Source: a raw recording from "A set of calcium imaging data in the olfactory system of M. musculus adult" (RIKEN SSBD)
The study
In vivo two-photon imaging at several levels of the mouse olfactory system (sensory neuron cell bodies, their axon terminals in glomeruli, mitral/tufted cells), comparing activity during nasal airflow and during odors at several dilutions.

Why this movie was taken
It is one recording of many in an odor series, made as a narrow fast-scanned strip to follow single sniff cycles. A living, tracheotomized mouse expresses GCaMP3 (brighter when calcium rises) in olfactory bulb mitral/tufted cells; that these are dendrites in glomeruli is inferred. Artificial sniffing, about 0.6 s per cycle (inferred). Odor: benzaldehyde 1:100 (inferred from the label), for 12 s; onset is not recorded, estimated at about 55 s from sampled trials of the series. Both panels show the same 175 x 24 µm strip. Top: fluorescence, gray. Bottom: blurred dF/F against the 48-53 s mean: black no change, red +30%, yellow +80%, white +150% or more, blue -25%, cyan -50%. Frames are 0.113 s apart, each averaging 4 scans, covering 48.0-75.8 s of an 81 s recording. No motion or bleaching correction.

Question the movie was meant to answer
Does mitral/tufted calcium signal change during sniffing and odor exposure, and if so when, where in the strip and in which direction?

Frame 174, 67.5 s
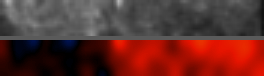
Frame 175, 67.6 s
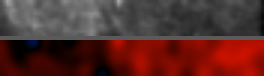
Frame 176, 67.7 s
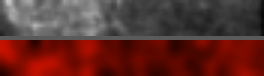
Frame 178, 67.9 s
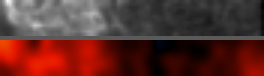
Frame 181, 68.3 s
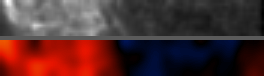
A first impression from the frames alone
Rhythmic drive passes from neighbour to tuft within about one sniff cycle. Seen: the neighbour's last pulse is near 66.9-67.0 s. Its next pulse, due about 67.5-67.6 s, is missing. The tuft surges at 67.7-67.8 s, which is where its pre-odor 0.6 s schedule places a crest (54.0, 54.6 s and onward). At odor onset the reverse happens about as quickly: the neighbour jumps at 55.3 s and the tuft slips below its mean from 55.7 s, when its own crest was due. Inference: the exchange is gated sniff by sniff. Candidates are fast inhibition from the driven glomerulus, or benzaldehyde directly reducing the tuft's sensory input. Gradual adaptation alone would not predict so abrupt a handover.

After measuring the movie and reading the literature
Silenced olfactory glomerulus resumes near its old sniff beat
In four of four repeats at one site, a patch of a mouse's smell centre lost its sniff-by-sniff pulses while an odor drove its neighbor, then pulsed strongly again about one sniff after the neighbor's last pulse and close to its old beat; the cause is untested, and nothing shows that activity was handed from one patch to the other.

No odor or airflow trace, blank trial, sensory-axon imaging or drug test exists here, so what causes this is untested. What follows is four of four trials of one glomerulus pair, one odor, one dilution.

A mouse whose nose is ventilated artificially shows two neighboring olfactory regions pulsing with each 0.6 s sniff. Before odor both pulse, the left tuft 0.35-0.38 of a cycle after the right glomerulus. They share the sniff as a clock.

When benzaldehyde is inferred to arrive, the right region jumps at 55.1-55.3 s and the left region's next due pulse is missing, four of four. During odor, none of 61 left pulses reached the smallest pre-odor size, whatever stray-light correction was used. The left trace does carry a ripple in the right region's phase, equal across the strip, as stray or neuropil light would be.

At offset the right region's next pulse is absent and the left region makes its first full pulse when its old schedule predicts, 67.54-67.77 s, four of four. Its phase is kept to about 0.05 cycle, or 0.09 at the limits of the measured sniff period; my earlier figure of 0.02 assumed the period. The left plateau then overshoots and its pulses grow, while the right region's pulses stay below 0.01.

Some measurements limit the claim. A smaller left pulse comes about 0.25 s after the neighbor's last crest in all four trials, and in movie 22 it is already of pre-odor size. The left rise takes until 68.6-69.1 s to near completion, and in movies 22 and 24 it starts before the neighbor's fall. Left mean level recovers during odor in movie 24 and less in 25. So 'drive passes' is not supported, and 'within one cycle' holds for the pulses, not for the whole exchange.

Could processing make it? Four-scan averaging gives about five samples per sniff, enough to see pulses but smoothing their timing. The strip averages many dendrites and some out-of-focus light, which affects the suppression's depth. dF/F scaling cannot create the pulses, which are in the gray panel. The excerpt ends at 75.8 s, so recovery is cut. Drift is about half a micrometer with no jump at offset.

Lost input to the tuft (50%) and lateral inhibition (45%) remain nearly even; evidence in print points both ways. Rebound of odor-suppressed mitral/tufted glomeruli is already published (PMC13066794). What is left is the sniff-resolved switch near the old phase, which the unavailable source paper may itself show.

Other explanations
1) Lateral inhibition from the driven neighbor or unseen glomeruli (about 45%). For: timing matches at both edges in 4 of 4; rebound after release is expected. Against: L's mean recovers in movie 24 with R still near +2 dF/F. Adapting inhibition could explain that.
2) Airflow change at valve switching as sole cause (about 5%). No flow trace, so not excluded. Against: after odor L's pulses grow (amplitude 0.07-0.08 to 0.13-0.15) while R's fall from about 0.10 to under 0.01.
3) Gradual adaptation of L: does not explain the step; may explain the slow climb within the odor and the 3-4 sniff build-up. Can coexist.
4) Motion, focus or bleed (under 5%). Lateral drift up to 2.2 display pixels (about 0.5 µm), vertical about 0.1, no jump at the offset. Bleed has R's phase and would lower L as R falls; the L pulse survives with no correction.
5) Indicator kinetics: R's smooth fall (time constant about 0.5-0.7 s where the fit converged, movies 22 and 24) may be calcium-indicator decay, so R's true drive may end sooner than the trace shows.

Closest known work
Nearest: PMC13066794 (opened by passages). In awake mice, mitral/tufted glomerular dendrites show OFF responses anticorrelated with ON responses, including rebound excitation of glomeruli suppressed during odor; it suggests release of odor-evoked inhibition. Same: cell type, compartment, direction, rebound. Left as new here: the switch resolved at single artificial sniffs and the pulse returning near its old phase, in one glomerulus pair.
PMC8059884 (opened by passages): suppressed mitral/tufted calcium nearly always with suppressed glutamate; not this offset.
PMC6597857 (opened by passages): artificial inhalation and inhalation-linked suppression of mitral/tufted cells; no offset exchange in the passages read.
PMC7335155 (opened by passages): sensory-neuron antagonism and inhibitory responses; different level, no offset timing.
PMC13116878 (opened by passages): basal glomerular activity partly driven by airflow.
PMC3610170 (opened by passages): apparent offset responses can come from sniff bursts; regular 0.6 s pulses here argue against that.
PMC8127944 (opened by passages): mentions rebound in tufted cells after inhibition.
PMC4585128 (opened by passages): habituation; nothing on offset.

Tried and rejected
Rejected: repeated frames and saturation; drift as cause; L's early-odor ripple as its own rhythm, since it has R's phase and is flat across the strip. Corrected on recheck: phase agreement 'within 0.02 cycle' depended on a fixed period; the early small crest is in all four movies, not three; R's mean does fall during odor, so 'driven constantly' would be wrong. Exponential fits of R's decay failed in movies 23 and 25, where the chosen last crest was one sniff too early; not used. Whether the surge follows sniff phase or clock time is undecided: first full L crests span only 67.54-67.77 s. The bleed coefficient assumes all early-odor L modulation is bleed; this sets the depth of suppression (-0.28 to -0.34 corrected, -0.09 to -0.18 uncorrected). Unresolved: movie 24's late-odor L modulation in R's phase.

